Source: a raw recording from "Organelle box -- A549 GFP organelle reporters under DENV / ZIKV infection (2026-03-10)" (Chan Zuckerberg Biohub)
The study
Live A549 human lung adenocarcinoma cells, each well carrying one GFP-tagged organelle marker, were imaged in 3D every 6 hours on a spinning-disk confocal in two uninfected wells, a Dengue-virus well and a Zika-virus well. The collection allows organelle markers and label-free cell appearance to be compared across these conditions.

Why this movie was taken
It is one uninfected control field (well A3) of the ACTB set, which has 31 uninfected, 16 Dengue and 15 Zika fields; nobody chose it for what it shows. Left: GFP-tagged ACTB, a marker for the actin cytoskeleton, as a maximum projection that may not span the cells' whole depth, with gamma 0.7; the brightest parts can saturate. Right: label-free phase, one plane, reconstructed from brightfield. Scale 0.353 µm per pixel. There are only 4 frames, at 0, 6, 12 and 18 h after the first frame; in the infected wells, filming began a few hours after virus was added (dose not given). Cells can move, divide or detach unseen between frames. Bleaching, drift and focus are uncorrected. Fields of one well may overlap and are not independent replicates.

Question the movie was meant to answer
How do the ACTB signal, cell shape and cell number in an uninfected field compare across the four time points, as a reference for infected wells?

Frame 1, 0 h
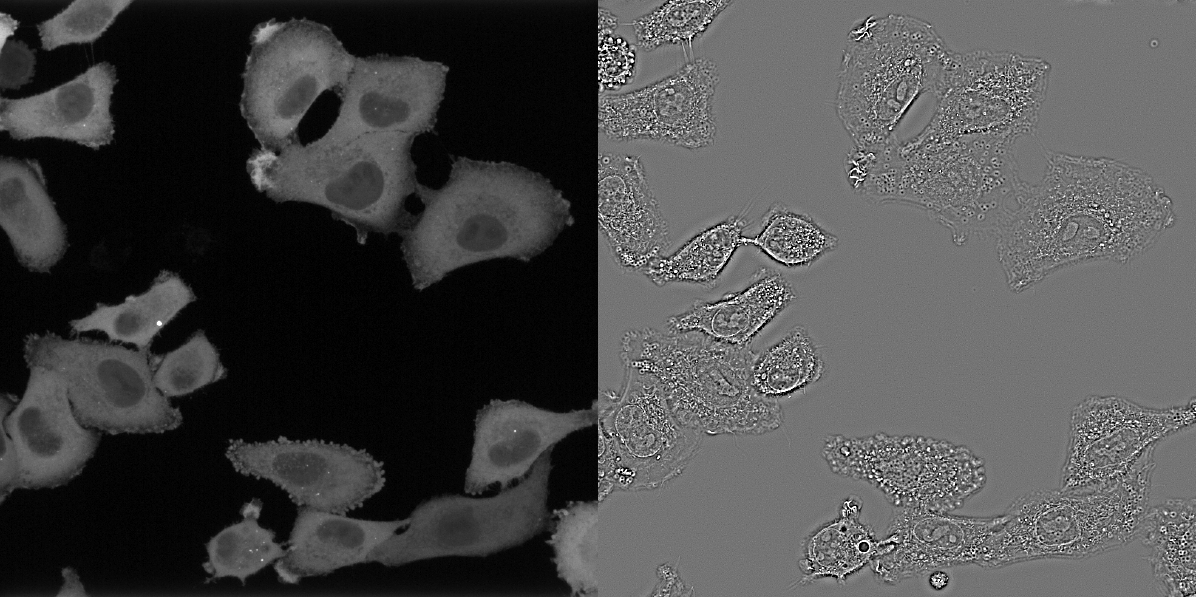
These A549 cells, a human lung adenocarcinoma line, carry GFP-tagged beta-actin. Actin cycles between soluble monomers and filaments: at the membrane, Arp2/3 and formins assemble filaments that drive ruffles and spikes, while myosin-bound bundles pull on adhesions. This turnover sets cell shape, movement and division, so the uninfected field supplies the baseline against which Dengue- or Zika-linked changes can be judged.

At the start the culture is sparse, with about twenty whole or partial cells, mostly spread and attached in small groups with open space to migrate or divide into. ACTB is mainly diffuse in the cytoplasm, probably a large monomer pool plus unresolved fine filaments, with few obvious stress fibres. Nuclei hold about 0.6 of the cytoplasmic signal, consistent with the known export of actin by exportin-6 (PMC6694222). Short spikes fringe many edges, and ACTB concentrates in folded ruffles at the free margins of the upper cluster, suggesting local filament assembly there. An elongated cell near the bottom instead has a beaded margin, coarse in phase, as do a compact dim cell at the upper-left edge and a bright cell at the lower-right edge. These beads are probably blebs, where membrane bulges from a contracting or locally detached cortex.

Two compact cells joined by a thin bridge are clear in phase but almost lack ACTB signal, so they probably express little of the tagged protein; cell counts should rely on phase. Their bridge may be left from a recent division, or may be a simple contact. A small, irregular cell with a rounded protrusion, beside the elongated beaded one, could be blebbing or retracting; one frame cannot tell.

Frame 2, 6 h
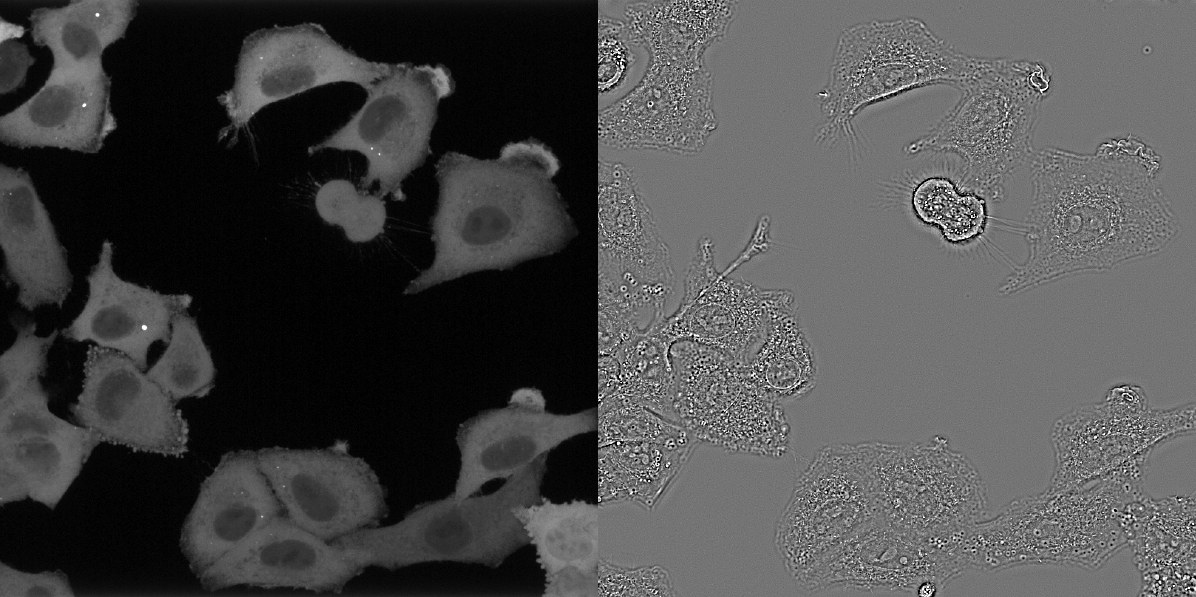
An uninfected cell in the upper cluster is dividing: the lower member, spread and ruffling at 0 h, has rounded up and is pinched into two lobes, a shape typical of cytokinesis. ACTB now fills both lobes evenly without the dim nuclear area, as expected after nuclear envelope breakdown. Thin fibres radiating from it are probably retraction fibres that keep it anchored; some reach the large right-hand cell. An actomyosin ring presumably drives the cleavage, but no ACTB band stands out at the furrow.

Its neighbours have loosened and changed shape, and ACTB-rich ruffles have appeared at new free margins, so actin assembly sites shift within 6 h while cytoplasmic signal stays broadly similar. Surface beading shifts too. Near the bottom, the elongated cell that was beaded at 0 h has smoothed and joined a tight trio, and the small irregular cell has probably re-spread into the same trio, which argues against either having been dying. In the left-hand group, by contrast, the margin of one spread cell has become more beaded, so its cortex may be contracting or detaching locally. The bridge between the low-ACTB cells is gone; a long process visible only in phase probably belongs to one of them, now against the left-hand group.

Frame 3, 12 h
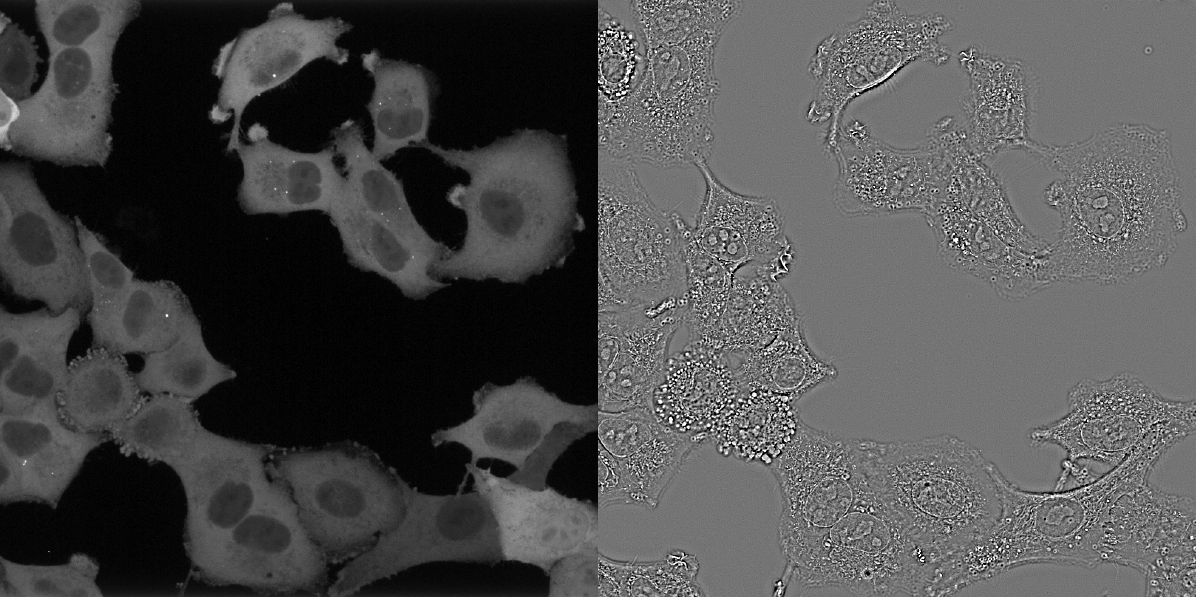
The cell caught in cytokinesis has finished mitosis, and its daughters have re-spread. No rounded pair remains in the upper cluster, and every nucleus there again excludes ACTB, consistent with rebuilt envelopes and renewed actin export. Which cells are the daughters is uncertain: two others lie closely side by side where the mitotic cell stood, while two have similarly notched nuclei. Notches are a weak clue, because a cell at the lower right has kept a notched nucleus since 0 h. The cluster now holds six nuclei, one more than this division explains, so a neighbour probably also divided, or a cell moved in, unseen.

In the left-hand group, two compact cells now carry beaded margins where one did at 6 h. They could be sisters from another division, but their coarse surface could also be blebbing from cortical contraction or stress. The cell near the bottom that was beaded at 0 h remains smooth, so beading need not lead to death.

This group has spread or migrated to meet the lower trio, closing the gap. The large right-hand cell has lost its outer ruffle and formed a smaller one facing its neighbours, while diffuse ACTB stays broadly similar. A low-ACTB cell persists in phase, attached to the left-hand group.

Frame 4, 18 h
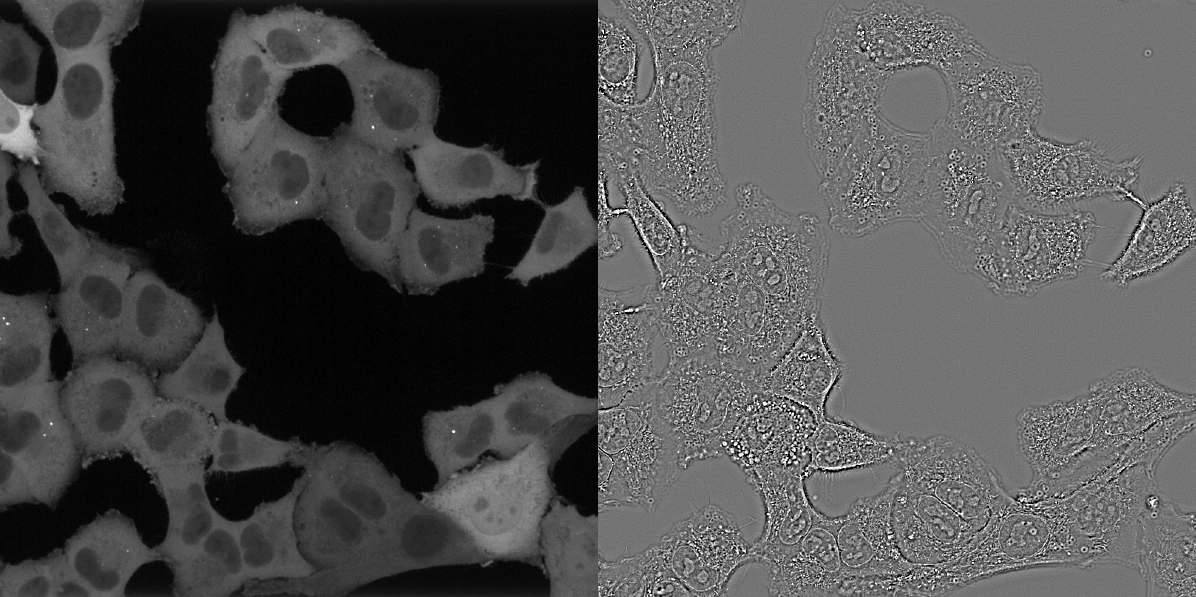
The uninfected population keeps growing, and cells divide and re-spread across the whole field faster than 6 h sampling can follow. Nuclei rise from about 30 to about 37, including partial cells and possible arrivals. In the upper cluster eight nuclei replace six. Two smaller cells stand in place of the large right-hand cell, joined by a thick, phase-bright bridge, so they are probably its daughters, perhaps not yet fully separated. Fine threads also tie one of them to a third cell, and could be retraction fibres or other thin contacts. The top cell has probably divided too, as two nuclei now occupy its arc.

Other groups show the same pattern. At the left edge, two narrow cells joined by a similar bridge replace a large spread cell. At the lower right, the cell with one notched nucleus now has two nuclei, and a domed cell in the lower group has two divided by a sharp phase line. Nuclei have also been added beside it. No cell is rounded in mitosis, so these divisions are inferred; where no border shows, two nuclei in one cell remain possible.

The upper cluster's cells have spread into contact around a closed gap, with lower, finely spiked margins. The large ruffles have mostly gone, though ACTB still concentrates at one probable daughter's tip, where the bridge joins. Diffuse signal is broadly similar.

One beaded cell has flattened, favouring transient rounding over death; its partner remains coarse in phase. The low-ACTB cell has spread widely, visible almost only in phase.

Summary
Uninfected A549 cells turn over ACTB between monomers and filaments, which lets them spread, move, round up and divide. Throughout, ACTB stays mostly diffuse in the cytoplasm and dimmer in most nuclei, with local enrichment in edge spikes and ruffles. At 0 h about twenty whole or partial cells form sparse groups, and a few have beaded, bleb-like margins. By 6 h one upper-cluster cell has rounded and is in cytokinesis, its ACTB filling both lobes and thin fibres probably anchoring it, while neighbours build ruffles at new margins; one beaded cell near the bottom has smoothed while another in the left-hand group has become more beaded. By 12 h the pair has re-spread with ACTB-dim nuclei, the left-hand and lower groups have met, and two compact neighbours are beaded. By 18 h the upper cluster has grown from four nuclei at the start to eight, and added nuclei or bridged pairs in the left-hand, lower and lower-right groups point to more divisions unseen between frames, perhaps with arrivals. The upper cells enclose a gap, and their large ruffles have mostly gone. One of the two beaded neighbours has flattened, so beading and rounding are probably reversible.

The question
The movie answers this partly. Visible nuclei rise from about 22 at 0 h to 23 at 6 h (the dividing cell counted once), 30 at 12 h and 37 at 18 h, with edge cells and low-ACTB cells making counts approximate. Cells with clear ACTB signal cover 34% of the field at 0 h and 53% at 18 h; three other uninfected fields, one from this well and two from the other, rise from 33–43% to 58–62%. Median cell ACTB signal falls by about 12% over the 18 h here, and by 0–13% in those fields, without collapse or general stress-fibre build-up; flattening, changing cell mix and uncorrected bleaching could each contribute. Shape varies most: cells loosen and one divides at 6 h, a few are beaded in every frame, most strikingly at 12 h, and most are flat and in contact at 18 h. Rounding, bleb-like edges and ruffle changes therefore occur without virus, and bleb-like beading also appears in other uninfected fields from both wells. A few fields cannot give the full normal range or show any infection effect; matched measurements across both uninfected wells and the infected wells are needed.

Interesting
1. A bright cell at the lower right and its neighbour at the field edge lack the usual dim nucleus. The bright cell's nucleus holds over 0.9 of the cytoplasmic signal from 6 h onward, against about 0.6 in most cells, and contains darker, nucleolus-like spots. Expression level alone does not explain it, because equally bright or brighter cells in another field of this well keep nuclei at 0.3–0.4. It could retain excess tagged actin or contain free GFP; cytoplasm above the nucleus could also contribute. The pattern is clear, the cause uncertain. Single z-slices, a GFP western blot of sorted bright cells and export inhibition in ordinary cells would help.

2. A few cells are almost visible only in phase, yet at least one probably persists and spreads by 18 h. They may have lost or silenced the tag while retaining untagged actin. I am confident of the low signal, not its cause. Phalloidin staining and genotyping of sorted cells would test this.

3. Notched or two-lobed nuclei are not confined to cells that may have just divided. Two appear in the upper cluster at 12 h, after the 6 h division, but a lower-right cell has one from 0 h to 12 h and two nuclei stand in its place at 18 h. The notches could be a lasting trait of these cancer cells, or a trace of nuclear reshaping or failed cytokinesis. Confidence in a cause is low. Imaging H2B and a membrane marker every 5–10 minutes would distinguish these.

